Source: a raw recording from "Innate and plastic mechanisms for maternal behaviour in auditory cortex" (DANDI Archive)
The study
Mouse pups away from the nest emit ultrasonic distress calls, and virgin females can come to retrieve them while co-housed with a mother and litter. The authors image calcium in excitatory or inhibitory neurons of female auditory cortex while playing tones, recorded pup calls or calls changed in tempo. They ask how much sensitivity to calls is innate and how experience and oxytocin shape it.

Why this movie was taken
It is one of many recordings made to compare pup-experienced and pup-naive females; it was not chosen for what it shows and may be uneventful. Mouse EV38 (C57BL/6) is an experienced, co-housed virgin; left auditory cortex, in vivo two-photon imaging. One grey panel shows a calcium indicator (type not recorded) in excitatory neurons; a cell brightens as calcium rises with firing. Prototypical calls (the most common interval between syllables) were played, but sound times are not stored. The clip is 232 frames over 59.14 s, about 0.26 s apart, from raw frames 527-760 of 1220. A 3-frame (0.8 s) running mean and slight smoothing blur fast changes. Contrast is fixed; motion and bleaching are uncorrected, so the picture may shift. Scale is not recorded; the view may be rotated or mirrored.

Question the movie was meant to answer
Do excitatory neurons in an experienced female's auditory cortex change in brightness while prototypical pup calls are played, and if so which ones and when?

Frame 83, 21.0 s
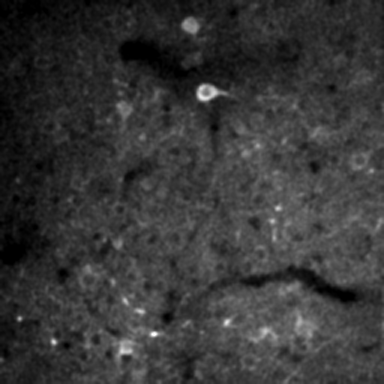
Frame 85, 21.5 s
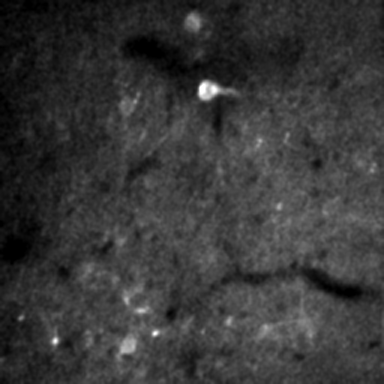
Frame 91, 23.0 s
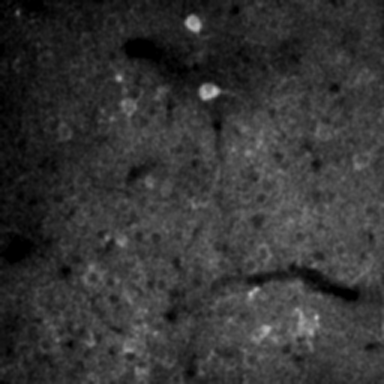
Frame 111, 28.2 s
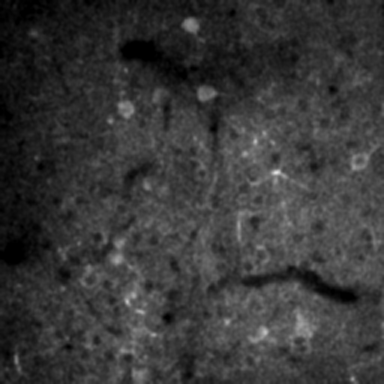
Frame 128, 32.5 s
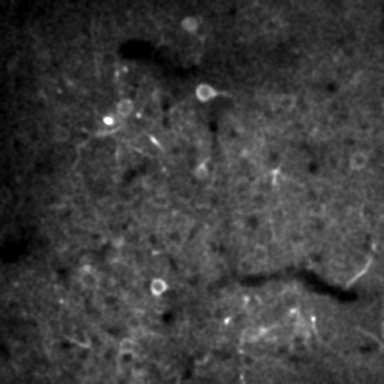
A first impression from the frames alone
Bursting somata look like rings at onset and like evenly filled discs during decay, suggesting a delayed, slower nuclear calcium signal. Frames: the upper neuron is a ring with a dark nucleus at 21.0 and 32.5 s, but a nearly even disc at 26.9-28.2 s and 36.9-40.2 s. The mid-field neuron is a ring at 36.4 and 59.1 s, but a filled disc from 40.2 to about 47 s. The lower-edge neuron is ring-like at 16.9 and 42.2 s and filled at 18.4 and 43.8-45.8 s. The soma above the large vessel is a filled disc while decaying early in the clip and more ring-like when reloading at 51.5 s. Established: calcium and small amounts of indicator can enter the nucleus, and nuclear signals are usually slower than cytoplasmic ones. Inference: these cells hold some nuclear indicator, so the nucleus fills late and outlasts the cytoplasm. That would explain the 'overfilled' soma of note 0 and may mark cells whose activity is strong enough to reach the nucleus, where calcium can drive gene expression. Clipping cannot explain the grey, unclipped discs late in decay; focus and smoothing could still contribute.

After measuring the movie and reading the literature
Cell centres brighten late and fade late
In strongly active auditory-cortex neurons of two mice, the middle of the cell body (probably the nucleus) usually brightens slightly after the surrounding rim and fades after it, so some cells start a burst as a ring and end it as a filled disc.

When a cortical neuron fires a burst, calcium enters the cytoplasm before the nucleus. The first reader thought this was visible by eye: cells begin as rings and end as discs. For two of the four named cells the pixels clearly agree; for one they partly agree, and for one the effect is weak. No nuclear marker, z-stack or second indicator exists here, so the mechanism is untested.

I restored a linear scale, registered frames and compared centre with rim. In the upper-vessel neuron the centre rose by 0.37 of the rim at frame 128 but 1.15 of it at frame 138, unclipped and in the same place. The lower-edge neuron went from 0.56 at frame 166 to 1.54 at frame 179 at similar rim brightness, and masks from the other bout agreed; an earlier bout of that cell reversed. The mid-field neuron's rings coincide with field displacement and its effect shrinks with a swapped mask. The soma above the large vessel vanishes as a case once plane-matched (1.07 to 1.06). A bright neighbour stays a ring.

Across three fields in two mice, 56 of 58 strong bouts had a higher centre-to-rim ratio on the fall than on the rise. With plane matching it is 46 of 48, though 4 of 6 in this movie. The strength cut-off was chosen afterwards: without it the count is 102 of 142, with 3 of 12 in another mouse and 1 of 2 in the naive one. Two movies show the same field, so cells are double-counted. Rim sectors show no bias (107 of 216). Delay runs from rim to centre in 34 of 35 traces, by roughly one frame.

Could processing produce it? A 3-frame mean, fixed blur and registration act equally on centre and rim and cannot turn a constant ratio into a loop; clipping is excluded frame by frame. The display is a projection of neither depth nor time beyond that mean, but a single plane cannot exclude depth shifts, and the one-minute excerpt limits bouts per cell. Rise ratios often rest on one averaged frame (30 of 58), so delays are estimates.

A late nuclear signal is the best explanation. That filling marks gene-switching activity is unsupported: it relates weakly to bout size or length.

Slow nuclear calcium is known. The jGCaMP8 paper says so; cultured neurons show a nuclear delay of tenths of a second, though an uncaging study found none. Nuclear filling by GCaMP is documented. The source paper could not be opened. What remains new is a within-bout measurement, useful for choosing ring-shaped ROIs, otherwise ordinary.

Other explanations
1. Focus or field displacement: real in the main movie (up to 4.6 px) and a serious confound for the mid-field cell and the soma above the vessel. It does not explain the lower-edge f166 bout, upper-cell bout 2, or rec_15980518, where p95 shift is 1.1 and 0.2 px. As general cause about 7%. 
2. Clipping or static indicator saturation: fills discs at the peak only; predicts one ratio per rim level, whereas unclipped frames show a loop. About 3%. 
3. Out-of-focus cytoplasm above and below the nucleus: a constant share of rim light cannot lag; tissue from another cell or depth with slower kinetics could. About 6%. 
4. Mask selection, baseline choice or noise: swapped masks hold for the upper and lower-edge cells and weaken the mid-field cell; another baseline and geometric masks hold. About 2%. 
5. Slow radial diffusion, or calcium-bound indicator crossing nuclear pores: variants of a slow nuclear signal, not separable here.

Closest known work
Nearest: PMC10060165 (jGCaMP8; opened) states that calcium signals in the nucleus are slower and that GCaMPs without an export sequence are only fairly excluded from it. Same principle; it is a methods remark, not a measured ring-to-disc loop. 
PMC9795003 (opened): cultured rat hippocampal neurons, Fura-2; nuclear flux peaks at 0.6 s v 0.2 s in the rest of the soma. Same order of delay; differs in culture, dye and evoked stimulation. 
PMC1950097 (opened): uncaged calcium crosses the nuclear envelope with no measurable delay at 2.5-11.6 Hz; speaks against an envelope barrier. 
PMC9699699 (opened): in vivo mouse S1, some GCaMP6m cells become nucleus-filled; slower transients in long-expressing GCaMP6m cells. Compares cells, not compartments within a bout. 
PMC5904127 (opened): nuclear GCaMP accumulation in culture; cytosolic and nuclear signals highly correlated. 
PMC4177405 (opened): nuclear filling after AAV GCaMP6, not in Thy1 lines. PMC8060029 (opened): ring ROIs, nucleus-excluded cells only. PMC10368568 (opened): nuclear calcium and gene regulation. PMC3589694 (opened): RGECO enters the nucleus, so cytoplasmic ROIs were used. 
Left as new: only a within-bout measurement in this dataset.

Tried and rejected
Clipping; mask selection; baseline choice; undelayed smoothing of the rim (beaten in 32 of 35 traces, by >0.01 R2 in only 16); reversed order, centre leading rim (34 of 35 against). Focus is rejected as the general cause but kept as a confound for two of the four named cells. Strong dependence on bout size was not found. Weak events were set aside by a cut-off chosen after seeing the data: without it 102 of 142 bouts agree, main movie 17 of 32. Experienced v naive could not be compared. An error in my first report, naming rec_15980532 as a steady example, and the double count of one field are corrected here.

